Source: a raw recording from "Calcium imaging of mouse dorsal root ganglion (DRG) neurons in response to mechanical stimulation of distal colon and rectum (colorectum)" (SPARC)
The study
The authors keep the mouse colorectum connected to its DRGs ex vivo in warm Krebs solution (32–34°C), stimulate the colorectum mechanically and then chemically, and record sensory neurons in whole ganglia to characterise their sensitivity and locate them across spinal levels.

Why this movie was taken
It is one of many recordings, covering several ganglia, mice and stimuli, and was not chosen for what it shows. It films the L2 DRG of mouse 20200515 (male, 23.8 weeks, saline group). VGLUT2 sensory neurons express GCaMP6f, brighter when calcium rises. The stimulus, read from the file name, is probably graded colorectal distension (15 to 60 mmHg); onset times are not recorded. Only a small share of a ganglion's neurons serve the colon. Top panel: widefield fluorescence, reduced in size. Bottom panel: same field, aligned, each spot's rise over baseline relative to its surroundings (black none, white 4%), lightly smoothed; it hides field-wide changes, and movement, focus shifts or debris can light it up. Rings or crescents during shifts are probably dust. 175 frames, 0 to 34.8 s, one in 12 kept, so brief events can be missed. Scale not recorded.

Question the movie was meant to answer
Do any neurons in this ganglion change their calcium signal during the recording, and if so which, when and how?

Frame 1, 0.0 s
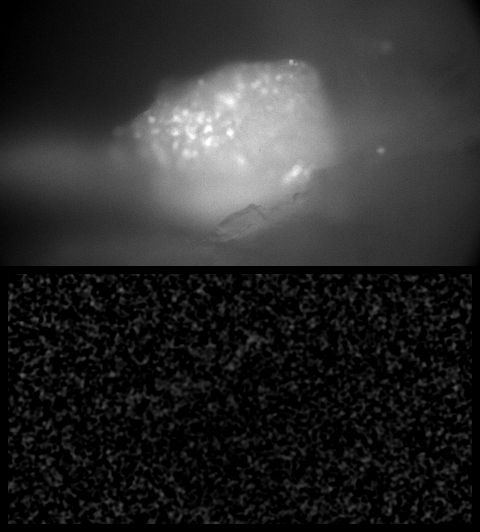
This lumbar ganglion houses the cell bodies of sensory neurons, each sending one axon branch to a peripheral target and the other to the spinal cord. Few, if any, are likely to end in the colorectal wall: in mice the splanchnic afferents of the colon and rectum usually have their somata at T10 to L1 (PMC6288476), and tracing from the distal colon labelled mainly L6, with fewer cells in S1 and T13 to L1 (PMC11263295). Most neurons here should serve other targets. Wall stretch opens mechanically gated channels in colonic endings, and the resulting spikes travel toward the cord. Spikes that also invade the soma open voltage-gated calcium channels there, so GCaMP6f in a VGLUT2 neuron reports firing as a fast brightening, followed by a slower fall as calcium is pumped out or stored. Graded distension, if that is the stimulus, would separate low-threshold from high-threshold afferents.

At the start the ganglion appears quiet. GCaMP6f outlines dozens of round somata, crowded near one tapering end, probably where a nerve or root joins, with others along the adjacent margin and a bright group at the opposite edge. Their brightness mixes resting calcium, indicator expression and depth, so the brightest cells need not be active; the diffuse glow is probably out-of-focus somata and axons. The rise-over-baseline map holds only faint speckle, with no soma-shaped signal, so no neuron is detectably above baseline, although a rise shared by the whole ganglion would be hidden.

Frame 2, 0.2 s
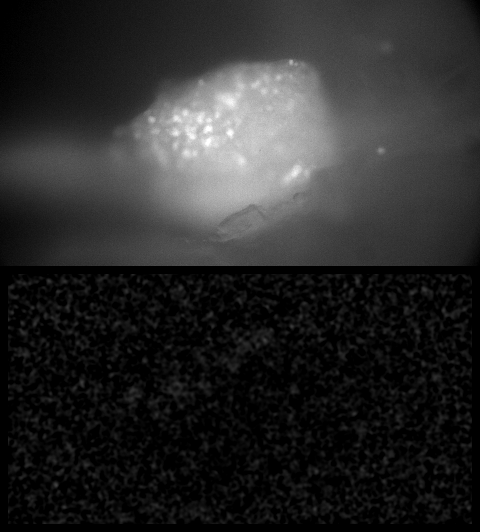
The ganglion's neurons remain quiet over these 0.2 s: no soma rises clearly above its baseline, and the same cells stay bright in the crowded cluster, along the adjacent margin and at the opposite edge. The rise-over-baseline map shows a very weak haze over the cluster and margin, already present in the first frame, but it is barely above the flicker and does not resolve into single cell bodies. The somata neither move nor sharpen measurably between the two frames, so a focus shift is a poor explanation for the haze; weak, unresolved glow at the start of illumination is more likely than many neurons gaining calcium together.

GCaMP6f typically takes tens to hundreds of milliseconds to brighten after spikes, so a strong burst early in this interval should be starting to show. In a similar preparation single action potentials usually raised GCaMP6f by more than 3% in DRG somata (PMC6513768), but a deep or blurred cell could still hide one here. This stretch therefore suggests little ongoing firing, but without an onset time it says nothing about sensitivity to distension.

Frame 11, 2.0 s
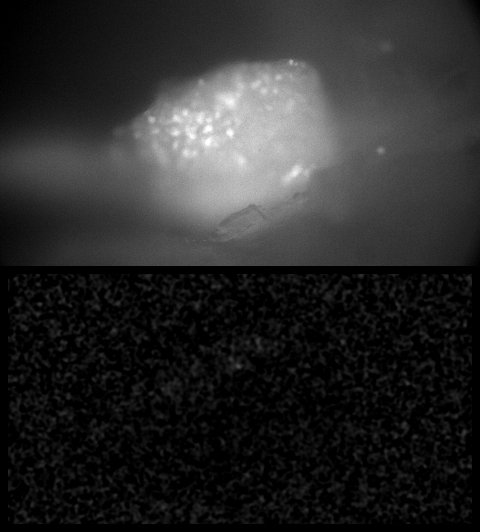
The ganglion's neurons stay largely quiet through 2.0 s, with no soma showing a strong rise. The weak haze over the crowded cluster and adjacent margin persists, but its patches shift and flicker instead of growing into round cell bodies. A neuron firing a strong burst should form a discrete, cell-sized signal that climbs and then decays over several of these frames.

The tissue stays in place and in focus, so movement does not explain the haze. Early bleaching of the brightest regions against a baseline taken later would fit better, though weak shared calcium activity cannot be excluded. One small spot beside the bright somata between cluster and margin strengthens until about 1.2 s and then holds a little above the flicker. Its rise is less than 1% of the local fluorescence, too small to call a response, because part of it may belong to the same haze. If it is calcium entry, it should brighten further in the same cell.

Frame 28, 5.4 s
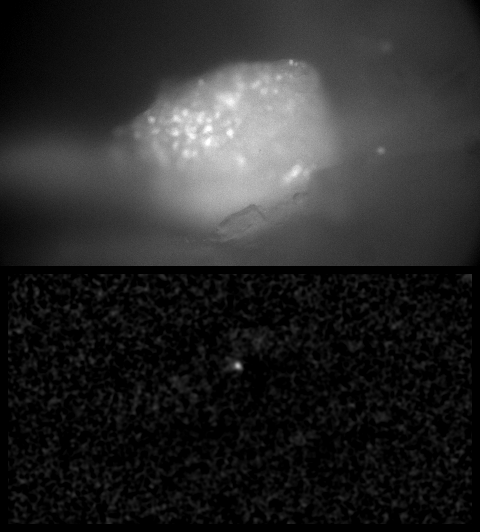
One neuron now appears to be taking up calcium, probably because it has begun to fire repeatedly. The small spot flagged beside the bright somata, between the cluster and the margin, stays weak, though just above the flicker, until 4.0 s. It then climbs steeply from 4.2 to 4.8 s and is still bright at 5.4 s. Single-spike GCaMP6f signals in DRG somata usually return to baseline within 1 to 2 s, and they begin to sum when spikes come faster than one every 2 s (PMC6513768). A climb over about 0.8 s that is then held fits a train of spikes, each letting in calcium before the last load is cleared.

The signal stays fixed, round and compact while the brighter neighbouring somata do not light up, which makes tissue movement a poor explanation. It is centred beside those somata, so it probably comes from a dimmer or deeper cell. The haze elsewhere still does not resolve into cells.

Colonic neurons are scarce or absent at this level in tracing studies, so a single responder could serve the colon or another target, and without an onset time spontaneous firing is equally possible. Whether the signal holds or decays should help show if firing is sustained.

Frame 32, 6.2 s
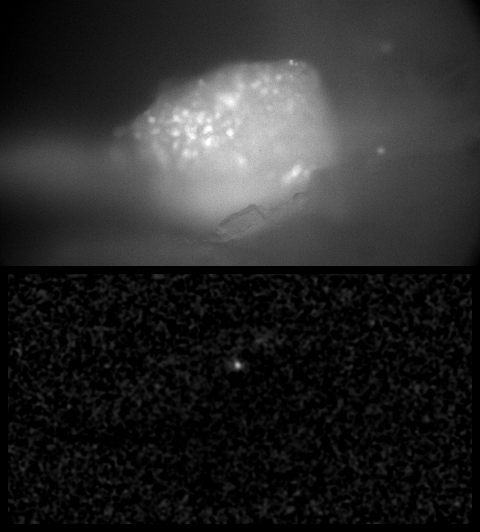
The single responding neuron is holding its calcium up rather than climbing further, so entry and removal are now probably close to balanced. Its compact signal, beside the bright somata between cluster and margin, stays about as strong from 5.4 to 6.2 s, with only small frame-to-frame variation, making a plateau of roughly 1.4 s since it first stood out.

Continued firing at a fairly steady rate would produce this, as expected of a slowly adapting afferent under maintained stretch. DRG somata are large and can clear calcium slowly, however, so a burst that has already ended could also leave a short plateau; a lasting hold would favour ongoing spikes.

No second neuron joins it. The haze over the cluster and margin weakens over the same interval while this cell does not, which suggests separate causes and further argues against movement as the source of its signal. Whether colonic stretch drives it remains unknown.

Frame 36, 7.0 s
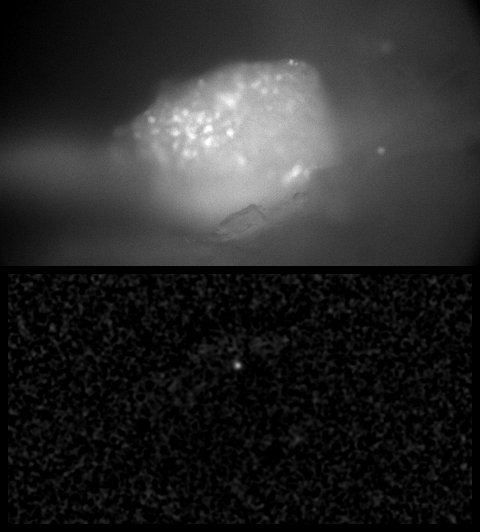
The responding neuron still holds most of its raised calcium, about 2.2 s after it first stood out, although the balance may be starting to tip toward removal. Its signal sags slightly, by less than a tenth, from 6.2 to 7.0 s, and the faint halo around it shrinks. The halo is probably scattered light from the soma, so its loss would fit a modest fall in calcium, but the change is close to frame-to-frame variation.

Slowing spike firing, as when an afferent adapts to held stretch, would produce such a drift, and so would slow clearance after a burst that has already ended. Continued decay would suggest that calcium entry has dropped; a renewed rise would point to more spikes.

No other neuron joins it. The weak haze over the margin and cluster stays about as strong as before and does not resolve into somata, so it does not follow this cell.

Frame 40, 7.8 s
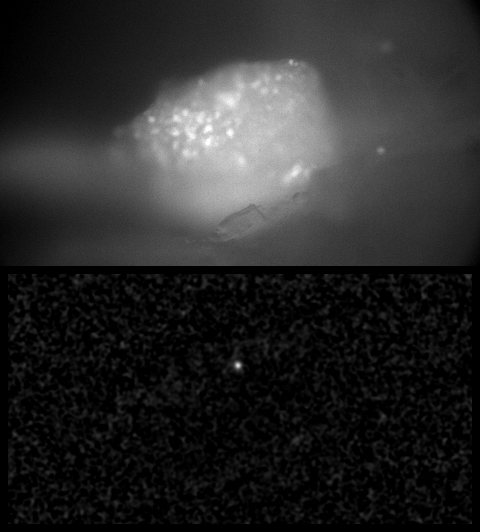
The responding neuron is probably still firing, and somewhat harder than before, because its calcium climbs past the earlier plateau. Its compact signal is lowest at 7.0 s, exceeds its previous best by 7.4 s and is about a tenth above it at 7.8 s, with the halo around the soma restored. Clearance after a finished burst can only lower calcium, so a renewed rise needs fresh entry, most simply through voltage-gated channels opened by more spikes. The slight dip at 7.0 s now looks like a brief lull or ordinary variation, not the start of recovery to baseline.

About 3 s of raised calcium with a second, higher phase fits an afferent whose stimulus is held or increased, but also spontaneous repetitive firing. Some caution is needed: the second step is small, and the separate spikes within the train are not resolved.

No second neuron clearly joins. A faint patch over the bright group at the opposite edge rises a little above the flicker from about 7.0 s, but it is diffuse and the tissue fluorescence there does not change clearly.

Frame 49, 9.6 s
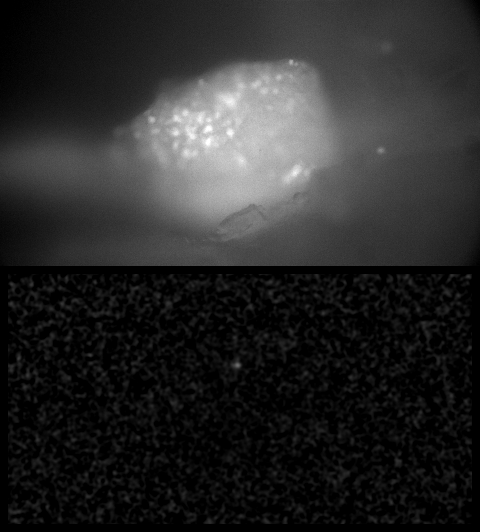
The responding neuron has probably stopped firing or slowed sharply, so removal now outpaces calcium entry. Its signal reaches its highest point near 8.2 s, then falls by a quarter by 8.8 s and to about half of its peak by 9.6 s. This one-directional loss is clearly larger than the dip near 7.0 s, and the neighbouring somata hold their place and sharpness, so a focus change is an unlikely cause.

The decay also clarifies the plateau: a cell that loses half its signal in under 1.5 s could not have held it for more than 3 s after one brief burst. Repeated spikes probably sustained it, and the slow-clearance alternative raised earlier now looks weak.

Release of colonic pressure, adaptation to held stretch, or the end of a spontaneous train could each explain the fall. No other neuron rises or falls with it, and the haze over the cluster keeps fading slowly.

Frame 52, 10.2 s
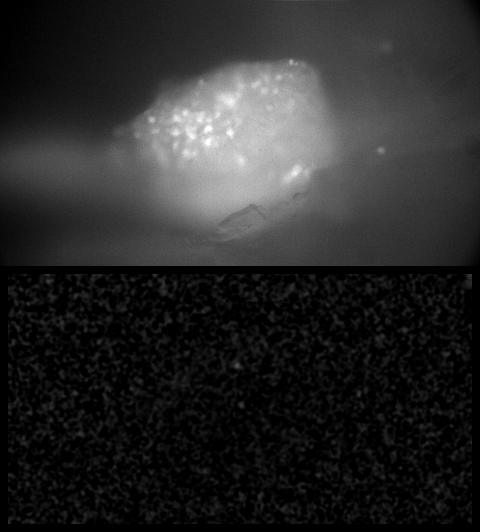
The responding neuron is still clearing its calcium, with no renewed rise to suggest another burst. Its signal falls by a further quarter from 9.6 to 10.2 s. The absolute loss per second is smaller than before 9.6 s, but the fraction lost per second is much the same, as expected when pumps remove calcium roughly in proportion to what is left. The slower fall therefore needs no special source, although sparse residual spikes or slow release from stores could add a little that cannot be separated at this brightness.

A second compact spot appears around 10.0 to 10.2 s, deeper in the ganglion from the responder, near the inner edge of the crowded cluster. It barely exceeds the flicker, so it is only a candidate. If a second neuron has begun to fire, this spot should persist or brighten at the same place; otherwise, it is probably noise.

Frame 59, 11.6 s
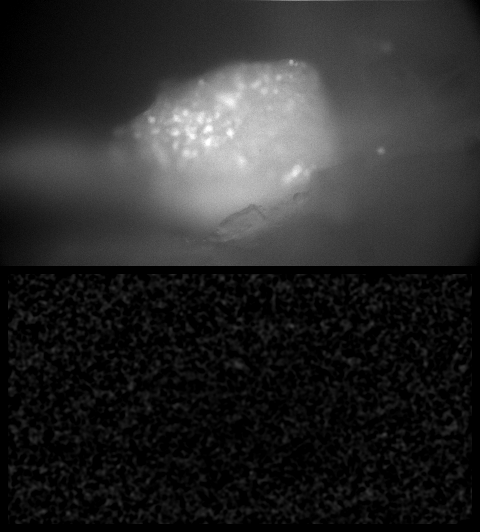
The responding neuron has now cleared the calcium load of its firing bout, so it has probably stopped firing or fires too sparsely to register. Its signal is back to the weak level it had before the bout by 10.6 to 10.8 s. A slight bump at the same place peaks at 11.2 s and leaves a weak, diffuse patch at 11.6 s. That bump is too close to the noise to count as a renewed response, although one or two spikes could hide within it.

From its peak near 8.2 s, the soma took about 2.5 s to return to its earlier level, not far from the 1 to 2 s reported for single-spike signals in DRG somata (PMC6513768). Recovery this complete means the cell can still extrude or store calcium, and argues against damage or a lasting calcium leak as the cause of the earlier rise.

The second candidate, near the cluster's inner edge, does not persist after 10.4 s and was probably noise. The ganglion therefore still shows one clear responder.

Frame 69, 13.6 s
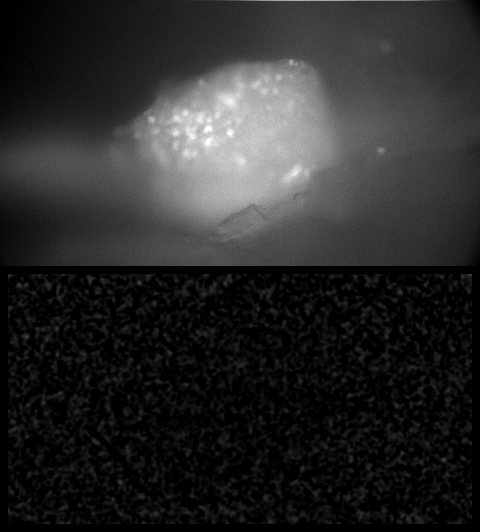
The ganglion is quiet again, and the responding neuron settles to rest: the slight patch left at 11.6 s lingers to about 12.2 s, and from 12.4 to 13.6 s its soma no longer stands out from the flicker. Calcium entry and removal are therefore back in balance near the resting level, with no sign of a new spike train, although isolated spikes could go undetected. No other neuron rises. The speckle at 13.6 s encloses no cell-shaped signal.

The haze over the cluster and margin has been fading gradually since the start and is now near the flicker, in step with a slow loss of about 1 to 2% in the ganglion's overall fluorescence. That fits bleaching better than sustained activity.

A single episode followed by more than a second of clear silence fits an afferent whose stimulus has ended, one that has adapted, or a pause in spontaneous firing. A similar response in the same cell at a later distension step would favour a stretch-driven afferent.

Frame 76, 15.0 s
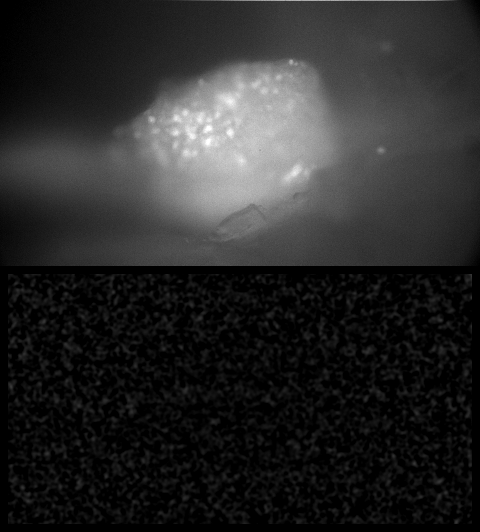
The ganglion stays quiet through 15.0 s, and the earlier responder remains at rest: its soma does not rise above the flicker at any point in this interval. Its silence since the last trace of the calcium load cleared now lasts about 2.5 s, so the episode looks like a discrete bout of firing rather than one burst in a rapidly repeating spontaneous rhythm. Slow or irregular spontaneous activity is still possible, as is a stretch-driven afferent whose stimulus has ended.

Near the tapering end, a very faint patch recurs at about the same place at 14.6 and 14.8 s, with a weaker trace at 15.0 s. It barely exceeds the flicker and does not form a clear soma, so it is not evidence of a second active neuron. Genuine calcium entry should make it stronger and cell-shaped.

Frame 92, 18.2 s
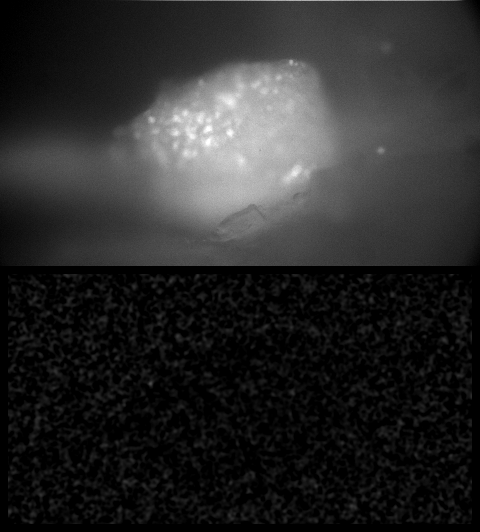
The earlier responder stays at rest, but a second soma, the bright one at the tapering end of the cluster, may be starting to brighten. After a flat first 14 s, the light from this cell, measured against its own surroundings, is about 2 to 4% higher by 16 to 18 s, and a weak trace over it comes and goes in the map from about 15.6 s before a tiny speck stands out at 18.2 s. The gain is only just beyond the cell's earlier variation, so it is a candidate at most. Calcium entry during a spike train should make it grow and hold in the same cell, whereas one or two isolated spikes should fade within 1 to 2 s (PMC6513768). The faint patch seen beside it near 14.8 s does not build up.

The first responder has now been silent for nearly 6 s, about as long as its whole rise and decay. That makes a rapidly repeating spontaneous rhythm less likely still, but it fits equally well a stretch afferent whose stimulus has ended, one that has adapted, or slow irregular spontaneous firing.

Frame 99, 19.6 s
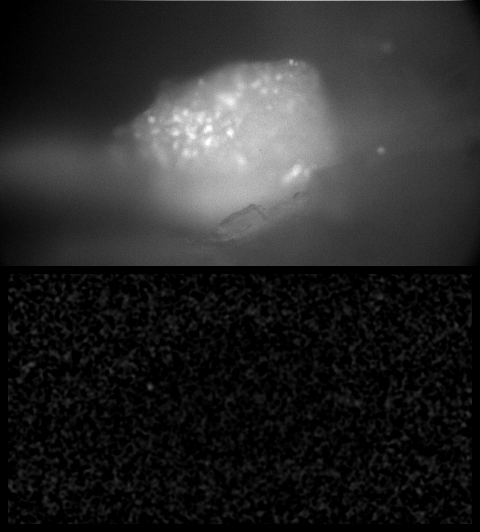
A second neuron may be slowly taking up calcium. The speck flagged at 18.2 s, on the bright soma at the tapering end of the cluster, weakens from 18.4 to 18.8 s without vanishing completely, then strengthens to a compact, clearer spot at 19.4 and 19.6 s. This continues a slow creep that began about 3 to 4 s earlier, with only small wavering on top, so it does not look like the quick jump and decay of a few closely spaced spikes. Sparse firing whose small signals merge is possible, and so is a slow calcium rise without clear spikes.

The signal is still much weaker than the first responder's plateau. The soma keeps its position and width, and the equally bright neighbours do not brighten, so a shift or focus change of the tissue is not an obvious cause, though the rise is still small. Continued growth would strengthen the case for calcium entry.

The first responder stays at rest, so if both cells are stretch afferents, they are not being driven together.

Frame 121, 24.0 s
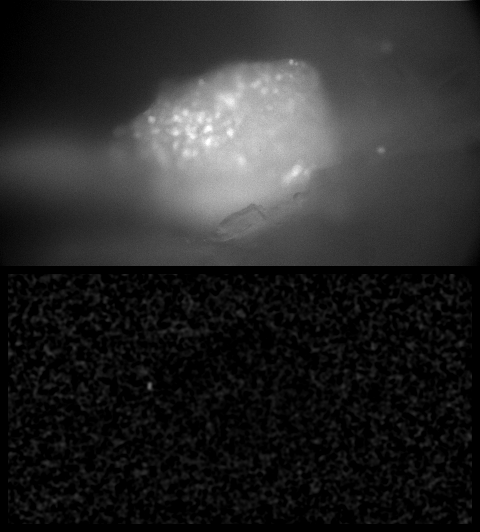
The second candidate neuron, on the bright soma at the tapering end, keeps brightening for more than 4 s, so random flicker and one brief burst are both excluded. The light from the whole soma, measured against its surroundings, is now about 7% above its earlier level, most of it gained by about 20 to 21 s and then nearly held. A shift would redistribute this light, not add to it, and sharper focus would narrow the cell, but the soma keeps its width and moves by only a few per cent of its diameter. Other bright somata do not gain, so slow tissue drift explains this poorly.

Low-rate tonic firing could produce it, with each spike adding calcium before the last load is cleared. However, the signal is narrower than the first responder's and lies slightly to the border side of the soma's centre. Uneven calcium, or a tiny fluorescent particle lying over that flank, could both give this shape. A fall while the cell stays in place would favour firing.

The first responder remains at rest, and no other neuron shows a sustained rise.

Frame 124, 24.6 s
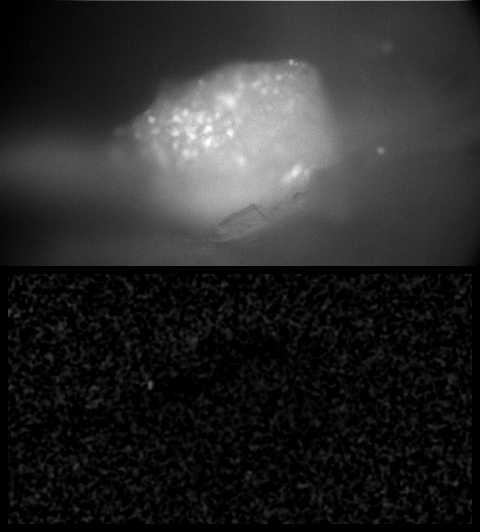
The second candidate neuron, at the tapering end, does not clearly change its calcium over these 0.6 s. Its signal holds from 24.0 to 24.4 s and looks only marginally weaker at 24.6 s, a difference no larger than its recent wavering and too small to count as the start of clearance. Steady low-rate firing could keep entry and removal balanced like this.

The signal remains narrower than the first responder's and sits slightly off the soma's centre. A sharper cell nearer the focal plane could account for part of that, but calcium diffusing through the cytoplasm should still light the whole soma fairly evenly, so the lopsided shape leaves room for a small fluorescent particle over one flank. Displacement of the cell itself is less likely, because the soma's total light, not just its edge, has increased.

The first responder stays at rest, and faint traces elsewhere do not persist as somata. The ganglion still has one convincing active neuron.

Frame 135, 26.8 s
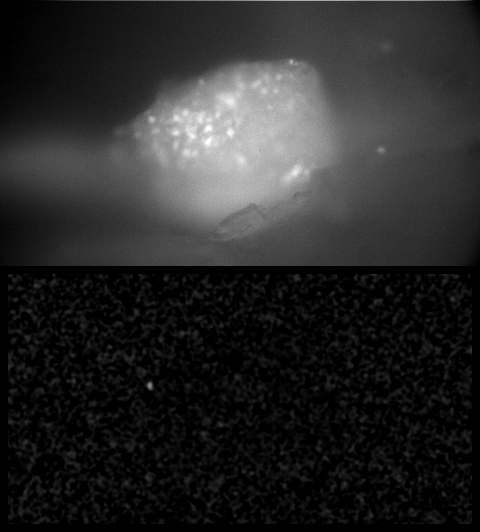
The second candidate, on the bright soma at the tapering end, strengthens again, so the marginal dip at 24.6 s was not the start of calcium clearance. Its signal wavers, higher at about 25.2 s and lower again at 25.8 s, then climbs to its strongest so far at 26.4 to 26.8 s, still in the same place. The soma's total light is now about a tenth above its level in the first 14 s. If this is calcium, entry has slightly outpaced removal for about 10 s, as low-rate firing that slowly quickens could do.

The wavering is no larger than frame-to-frame variation, so no separate rises and decays of spike bursts can be picked out, and firing remains unproven. The cell neither moves enough nor sharpens enough to gain this light through tissue drift. A slow calcium rise without discrete bursts, or a particle gathering over the soma's flank, could also fit.

The first responder stays at rest and no other soma rises, so nothing suggests a shared drive.

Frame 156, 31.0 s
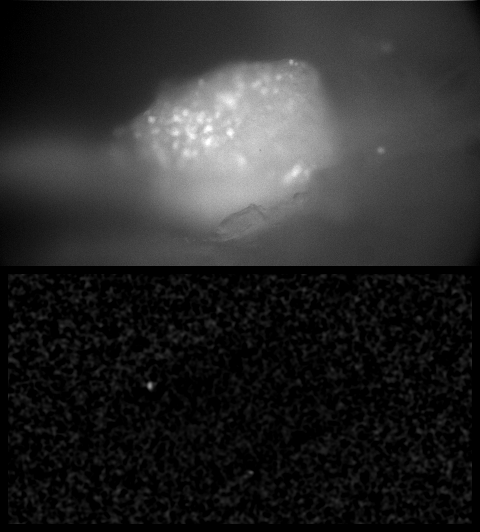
The second candidate neuron, on the bright soma at the tapering end, shows no calcium clearance and only a small further gain. Its signal is nearly level from 26.8 to 29.6 s, steps up slightly from 29.8 to about 30.6 s and is a little lower again at 31.0 s. If this is calcium, tonic firing or a steady leak must be replacing it about as fast as it is removed, because the first responder recovered within about 2.5 s of its peak. Single spikes in DRG somata usually give separate, decaying signals unless they come faster than about 4 per second (PMC6513768), and none can be made out here. That weakens the case for sparse firing, although this recording may be too noisy to resolve small signals.

At 31.0 s a short streak appears along the edge of the flake or membrane at the ganglion's border, where no soma is visible. It coincides with a very small shift of the tissue, so the streak is movement, not calcium. The candidate had been bright long before that shift.

The first responder remains at rest, and no other soma rises.

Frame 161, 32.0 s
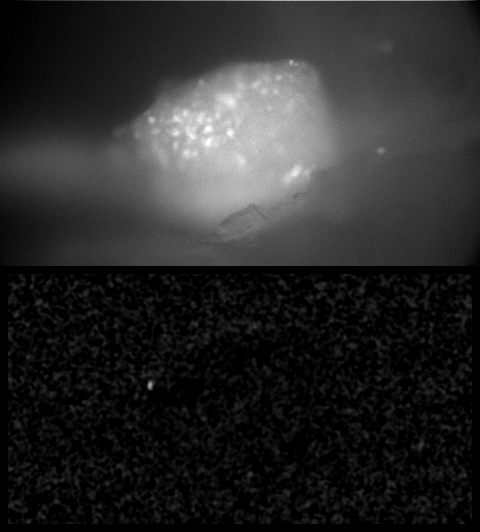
No neuron shows a distinct new bout of calcium entry; the ganglion itself shifts very slightly. From 31.2 to 31.6 s a faint arc follows its outer border, above the marginal somata, and a weak trace is left at 32.0 s. Neurons firing together would light up separate round cell bodies, so a line that traces the tissue edge fits movement better. The streak at the flake's edge fades over the same period.

The second candidate, on the bright soma at the tapering end, keeps its signal through this shift and is slightly brighter by 32.0 s. The displacement is only a few per cent of a soma's width, and the cell's total light stays more than a tenth above its early level, so movement can distort the spot's outline but hardly accounts for its rise. A slow calcium gain in this neuron, or added fluorescence from something lying over it, remains the better explanation.

The first responder stays at rest.

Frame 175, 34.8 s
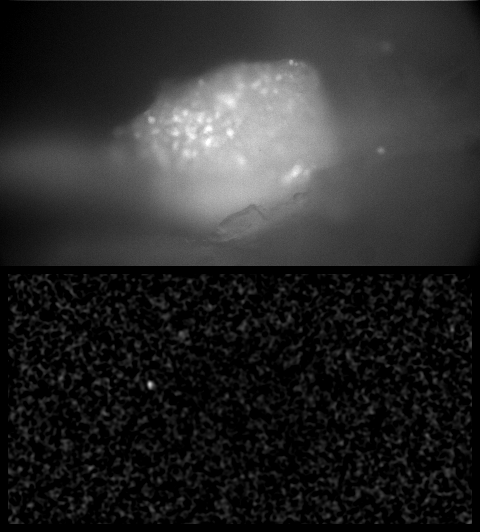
The second candidate neuron, on the bright soma at the tapering end, ends the recording still brightening, with no phase of calcium clearance. Its signal climbs between 32.0 and 33.0 s, then stays at its strongest level to 34.8 s, and the soma's total light finishes about 15 to 17% above its level in the first 14 s. At 33.8 s a faint line again follows the ganglion's nearby border, so slight tissue movement continues, but the cell keeps its width and no other bright soma gains comparably, which argues against drift. A slow calcium rise, from tonic firing or another steady source, or a fluorescent particle over one flank could explain it; only a return to baseline with the soma in place could have settled it.

The first responder stays at rest, now silent for over 20 s, and no other soma rises. The coarser speckle at 34.8 s also covers areas outside the ganglion, so it is noise, not shared activity.

Overall, one neuron shows a convincing calcium episode, rising from 4.2 to 4.8 s, peaking near 8.2 s and back to its earlier level by about 10.8 s. That probably reflects a single spike train, but without stimulus timing it cannot be assigned to colonic distension, least of all at a level where colonic neurons are scarce.

